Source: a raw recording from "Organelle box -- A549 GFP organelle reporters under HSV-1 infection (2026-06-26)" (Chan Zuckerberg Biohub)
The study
Live A549 human lung adenocarcinoma cells, each well carrying one GFP-tagged organelle marker, are left uninfected or given mCherry-tagged herpes simplex virus 1 (HSV-1) at MOI 3 and imaged on a spinning-disk confocal.

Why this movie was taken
It is one field of many in a systematic collection, not chosen for what it shows, and may be uneventful. This is well B4, with virus added; the marker is GFP-tagged ACTB (actin cytoskeleton). For this marker there are 32 infected fields (wells B4, C4) and 9 uninfected control fields (well A4). Top left: GFP-ACTB, the archive's maximum projection, which may not span the cells' whole depth. Top right: label-free phase, one plane. Bottom left: the virus's mCherry, which fills infected cells, one plane. Bottom right: Hoechst (DNA), one plane. Seven frames, at 0, 3, 6, 9, 12, 15 and 18 h after virus was added; 0.352 µm per pixel. Cells can move, divide or detach unseen between frames. Fluorescence is shown at fixed contrast with gamma 0.7, and the brightest parts can saturate. Bleaching, drift and focus are not corrected. Fields of one well may overlap and are not independent replicates.

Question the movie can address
Do the actin reporter, cell shape, DNA stain and viral mCherry signal change over 18 h after virus is added, and if so, how and when?

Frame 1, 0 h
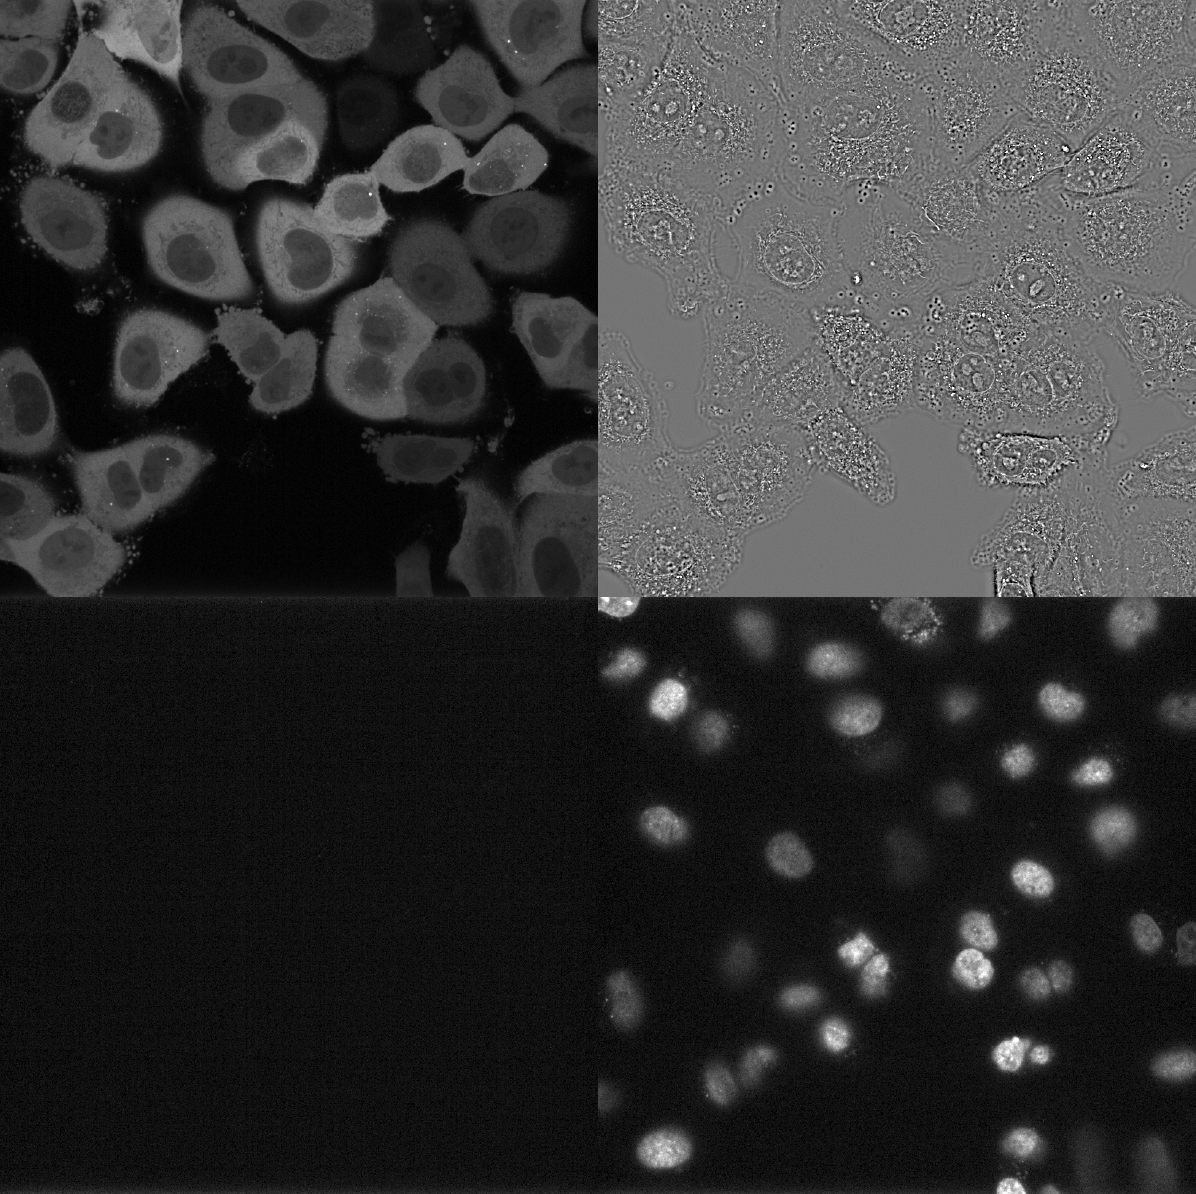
These are A549 lung epithelial cells growing as loose islands with bare substrate between them. Their actin cycles between soluble monomers and filaments, and the filaments build the cortex, the spreading edges and the anchorage to substrate and neighbours. HSV-1 is known from other work to fuse with the cell, travel to the nucleus, and express and replicate its DNA there, displacing host chromatin and often ending in rounding and loss of adhesion. The experiment asks whether and when those steps appear here, with mCherry reporting viral gene expression rather than entry itself.

At 0 h the cells look spread and attached, with granular cytoplasm, thin margins and clear nucleoli in phase. GFP-ACTB is mostly diffuse in the cytoplasm and lower in nuclei, with few distinct stress fibres, so much of the visible reporter is probably unpolymerised actin. Small knobs fringe some cells, perhaps filopodia, blebs or retraction remnants. Reporter level varies widely, and some cells visible in phase have almost none, so brightness must be judged cell by cell. Hoechst shows mostly oval, textured nuclei, some paired or lobed; part of their brightness range reflects focus in the single plane. No cell has detectable mCherry, as expected before viral proteins accumulate, which does not show whether virions have bound.

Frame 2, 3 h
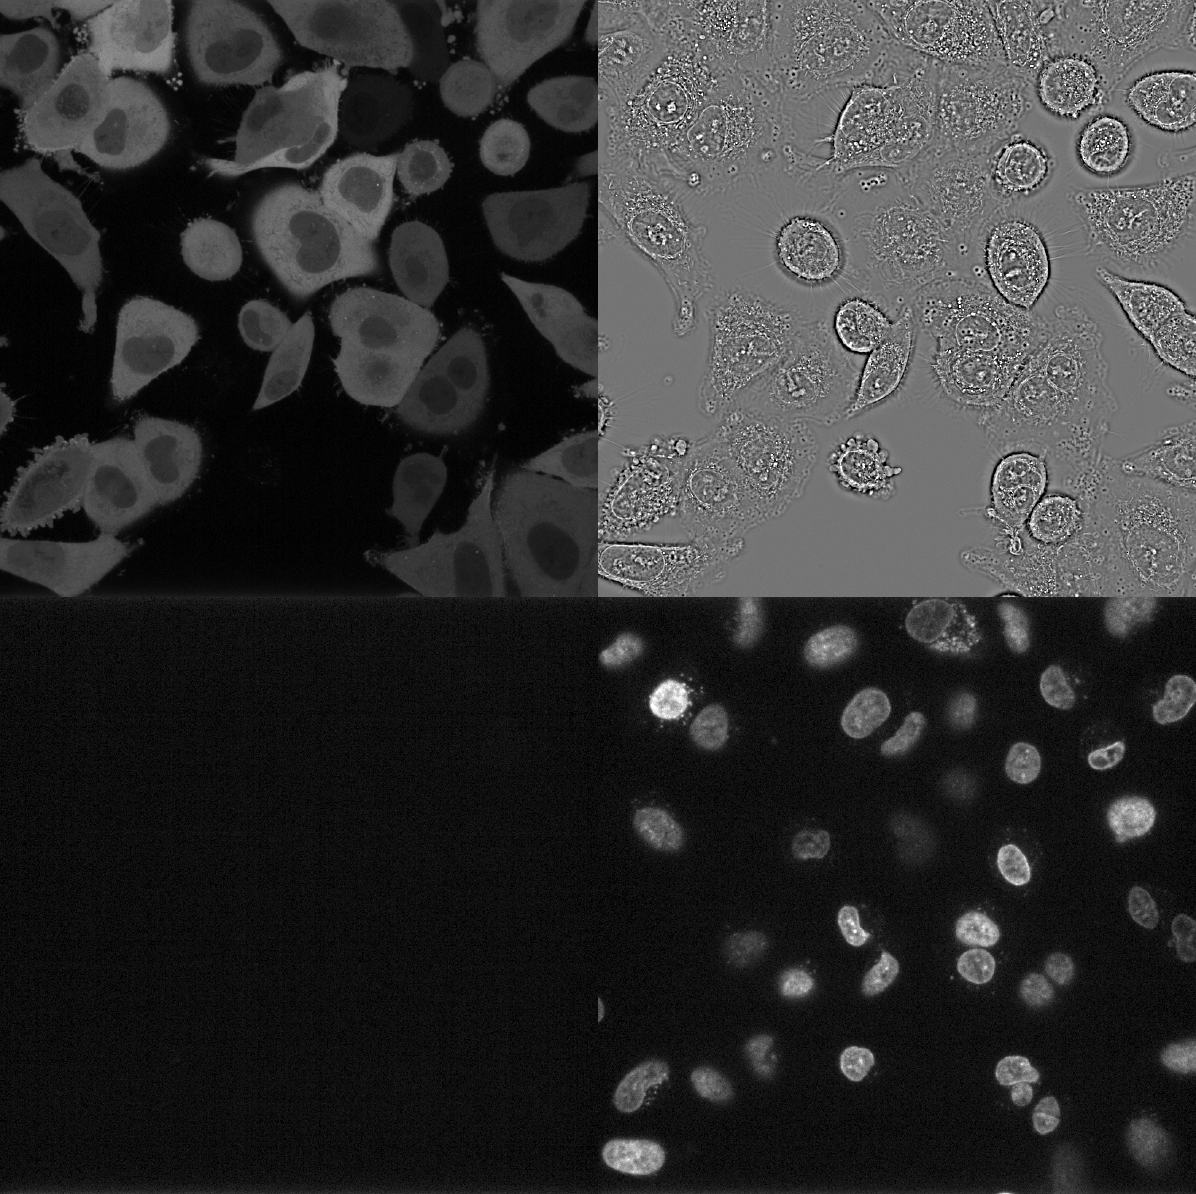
Within three hours many cells are losing their grip on the substrate and pulling inward, although viral mCherry is still undetectable. Several flat cells have become compact and dark-rimmed in phase, some trailing hair-like retraction fibres or bearing blebs, while neighbours stay spread. GFP-ACTB remains mostly diffuse, so the visible change is in actin-supported shape rather than a clear gain of stress fibres. A cell with almost no reporter also rounds up and blebs, so rounding does not require high reporter expression.

The rounded cells' nuclei lack condensed chromosomes, which argues against mitosis. Uninfected fields on the same imaging schedule spread over this interval, with little rounding outside mitosis, which argues against light stress and for an effect of the inoculum, with mCherry lagging. In infected fibroblasts, the virion protein vhs already destroys 20–30% of cellular mRNA per hour by 2 h, and many adhesion proteins fall by 8 h [PMC7925104]; whether that acts fast enough to loosen cells by 3 h is a guess.

Hoechst now outlines many nuclear rims, and one nucleus shows dark cavities. Control nuclei show no such shift, so early chromatin displacement is plausible, although nuclei lifted by rounding and nucleoli could contribute.

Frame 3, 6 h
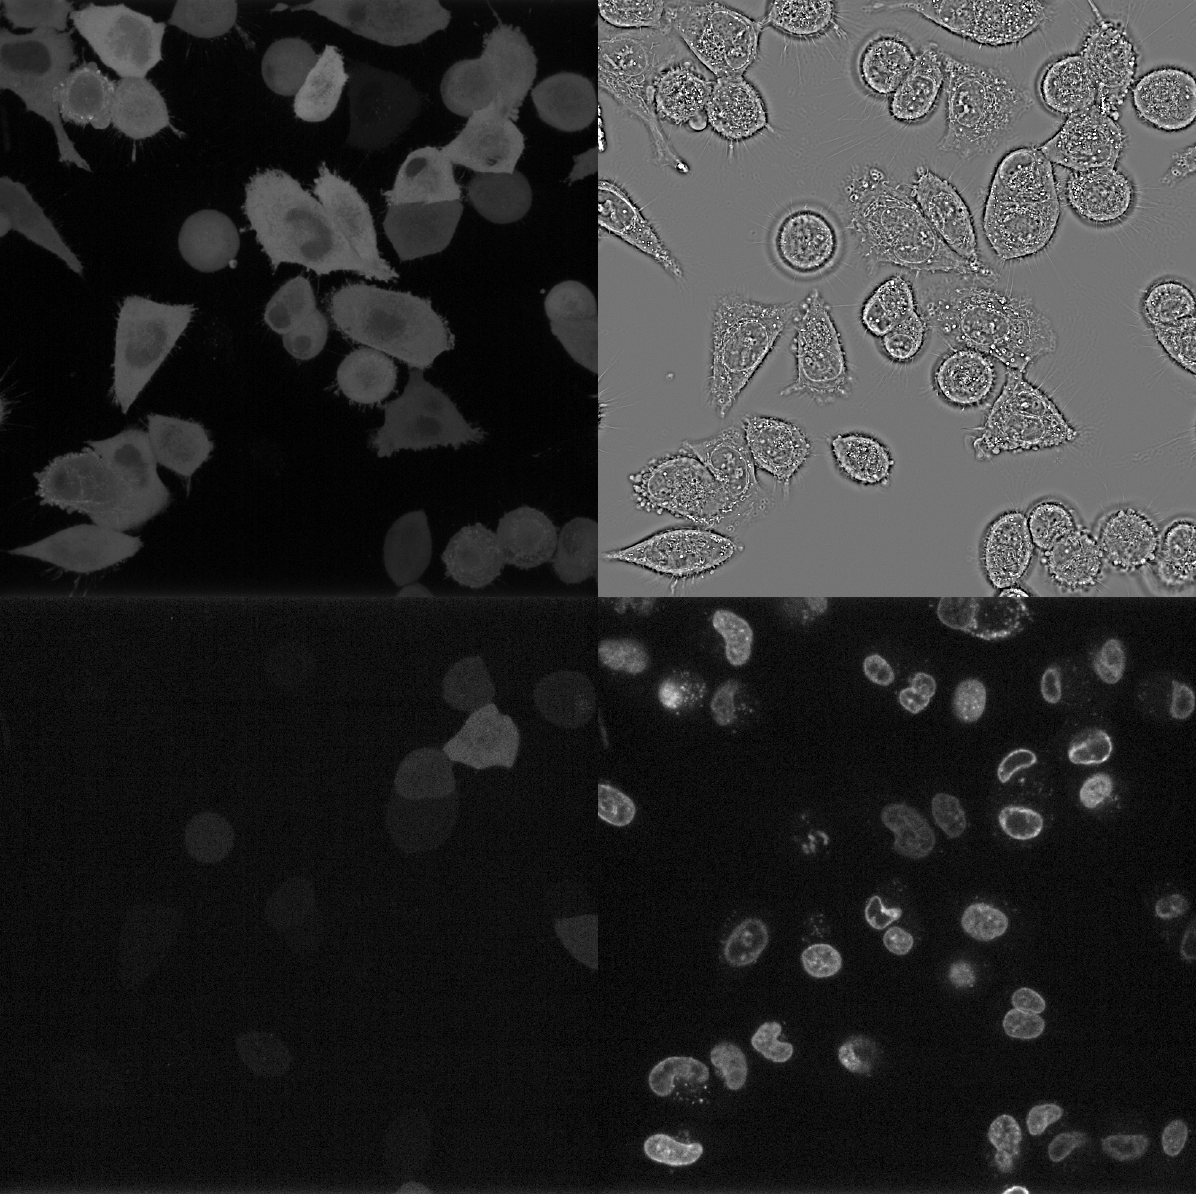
Viral gene expression has become detectable. Faint mCherry fills perhaps a dozen cells, at uneven levels, so infection is probably progressing at different rates. Most of the clearest hollow nuclei belong to mCherry-positive cells: Hoechst is confined to a thin rim around a dark interior, most strikingly in the cluster containing the brightest cell. This fits viral replication compartments growing and pressing host chromatin against the envelope, although the compartments are unlabelled. It strengthens the chromatin-displacement reading of the cavity-bearing nucleus at 3 h, which lay close to that cell's present position.

Rounding and retraction spread, but do not track mCherry: one rounded group has little or none, while the brightest cell remains angular. GFP-ACTB stays mostly diffuse, with spiky margins but no clear stress-fibre gain. Two tightly pressed positive cells keep a sharp GFP boundary, arguing against fusion. The reporter-poor cell that was blebbing has probably smoothed and now expresses mCherry, so its blebbing was not terminal. One round positive cell has only scattered Hoechst rods, either mitotic chromosomes or disrupted chromatin.

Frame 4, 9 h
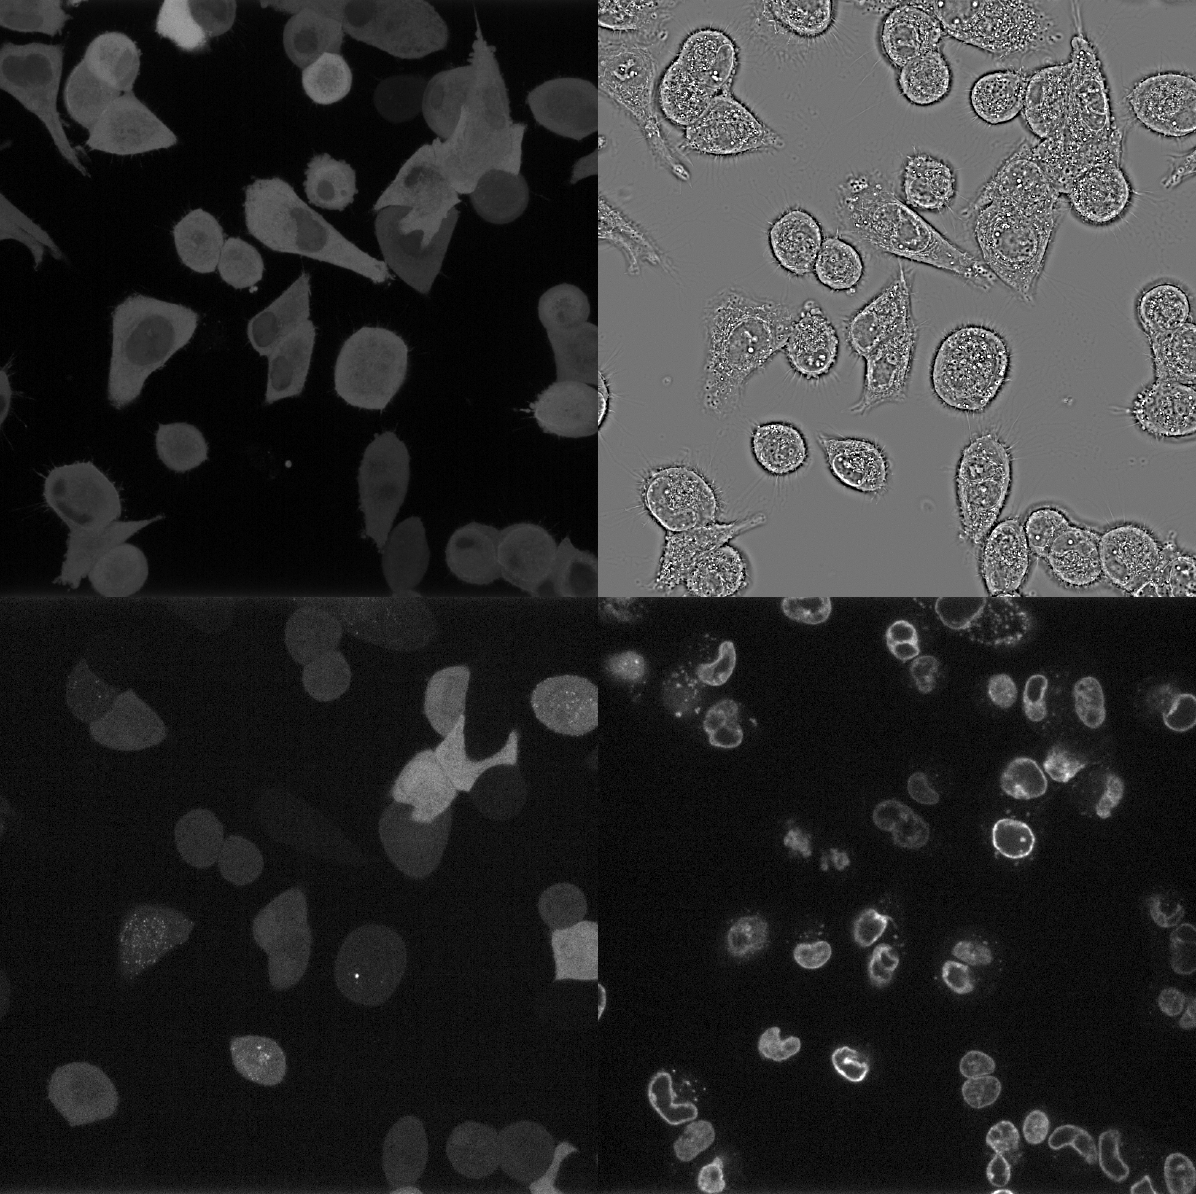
Viral gene expression is accelerating and spreading: most cells now contain mCherry, and the cluster that led at 6 h is much brighter. Nuclear remodelling advances with it. Hoechst is reduced to thin rims in more positive cells, and to a rim with an internal clump in the reporter-poor one, as expected if replication compartments are displacing host chromatin. A few cells also hold mCherry puncta, possibly viral protein assemblies or vesicles.

The round positive cell with Hoechst rods has been replaced by two positive round bodies in contact, each with its own clumped chromatin. This favours mitotic chromosomes and a division under way despite early viral expression, but the split itself fell between frames and neither chromatin mass has re-formed a smooth nucleus.

Adhesion remains dynamic. One rounded positive pair has respread despite hollow nuclei, and the brightest cells stay angular with long arms, while other flat cells round up. A flat cell and its round neighbour now appear as one compact outline with two nuclei. Those two nuclei already lay side by side in one seamless GFP outline at 0 and 3 h, and only at 6 h did a boundary show between them. This may therefore be a binucleate or closely joined pair pulling together again rather than new virus-driven fusion. GFP-ACTB stays diffuse, with some smoother margins but no stress-fibre gain.

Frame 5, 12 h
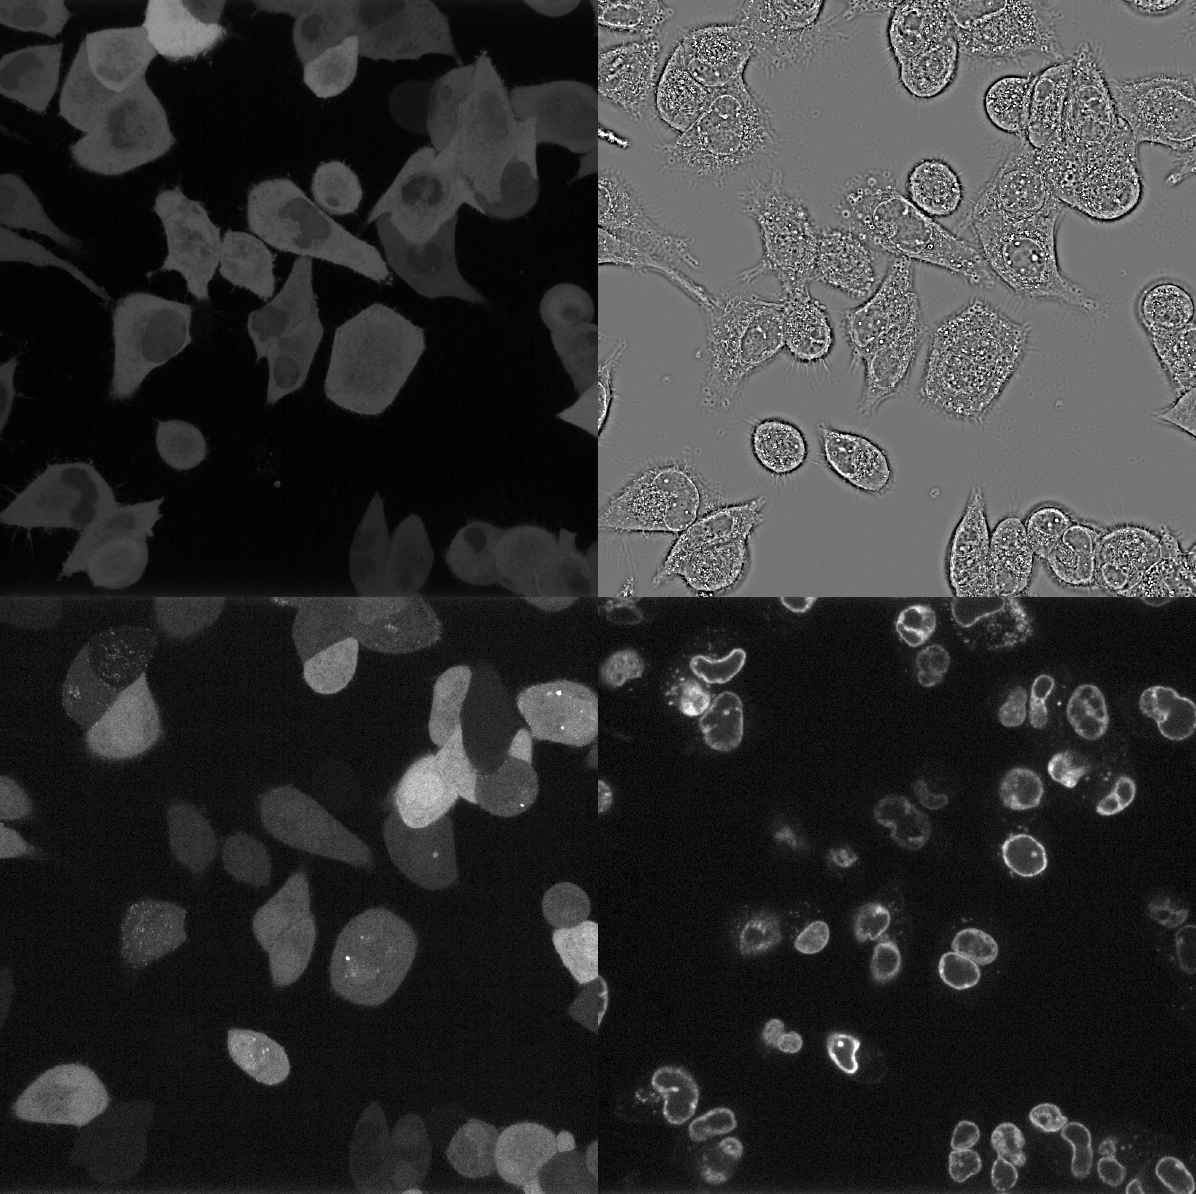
Viral gene expression keeps rising while some cells regain part of their grip. mCherry brightens in most cells, including the elongated central one that was barely positive at 9 h, and puncta become more numerous in several. In the brightest cell mCherry now stands out over the nucleus, through nuclear accumulation or greater thickness there.

Several rounded cells have flattened with angular or spiky edges, among them the two presumed daughters, so early rounding is reversible in individual cells and a poor marker of terminal damage. The recovery is small across the field: the area covered by reporter rises only from about 35 to 40%, against 61% at 0 h. One nearly mCherry-negative cell remains round. Respreading requires renewed actin-driven protrusion and adhesion, yet GFP-ACTB stays mostly diffuse, without clear stress fibres.

Hoechst rims surround dark interiors in more nuclei, consistent with continuing chromatin displacement; the presumed daughters' chromatin remains faint and clumped. The compact two-nucleus outline has spread into one polygon with no internal GFP or mCherry boundary, favouring a binucleate cell over overlap. It resembles the single outline these nuclei shared at 0 and 3 h, so fusion during infection is not required. Sharp mCherry borders elsewhere show that fusion is not general.

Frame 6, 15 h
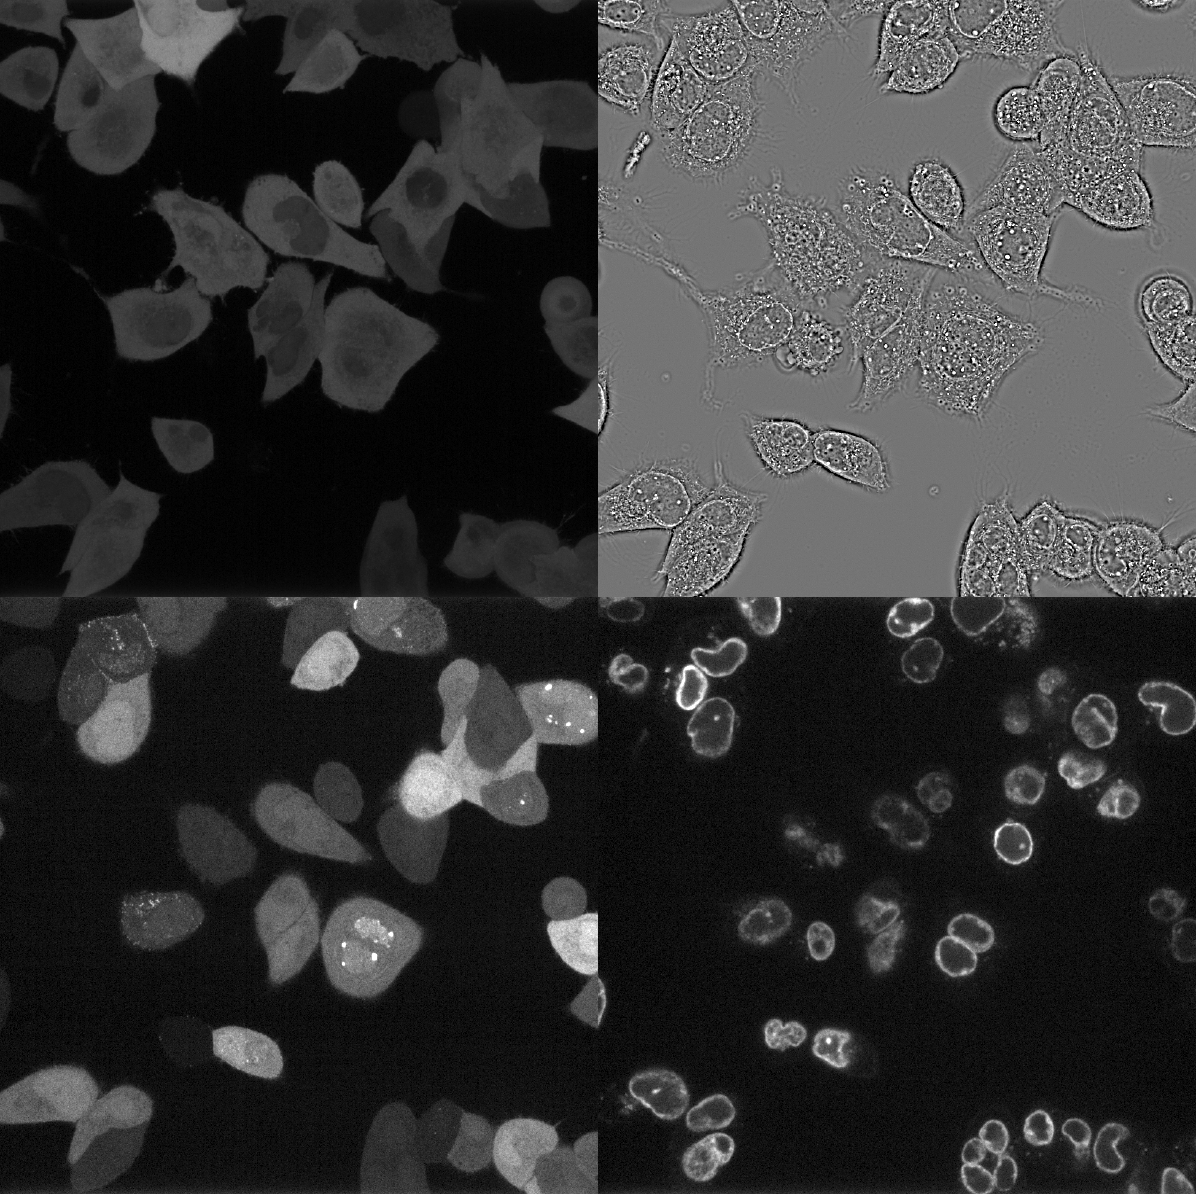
Infection is entering a phase in which mCherry-tagged viral protein probably gathers into assemblies. In the binucleate polygon, a few specks have become a granular mass and bright foci lying over both Hoechst-hollow nuclei, as expected if viral proteins collect in replication or capsid-assembly compartments. Other cells carry foci over the nucleus, while two hold puncta in the cytoplasm or along the cell border; these could be virions in transit or vesicles, and one plane cannot decide.

Spread continues in single cells: the round cell beside the elongated central one has turned mCherry-positive and oval, while another round cell has become more angular with mCherry still very faint.

The two presumed daughters now share one GFP and mCherry outline around two clumped chromatin masses, suggesting failed cytokinesis or fusion. Another pair keeps its dark mCherry boundary. GFP-ACTB remains diffuse as cells spread. One cell lacking detectable GFP and mCherry blebs, so blebbing does not track viral expression.

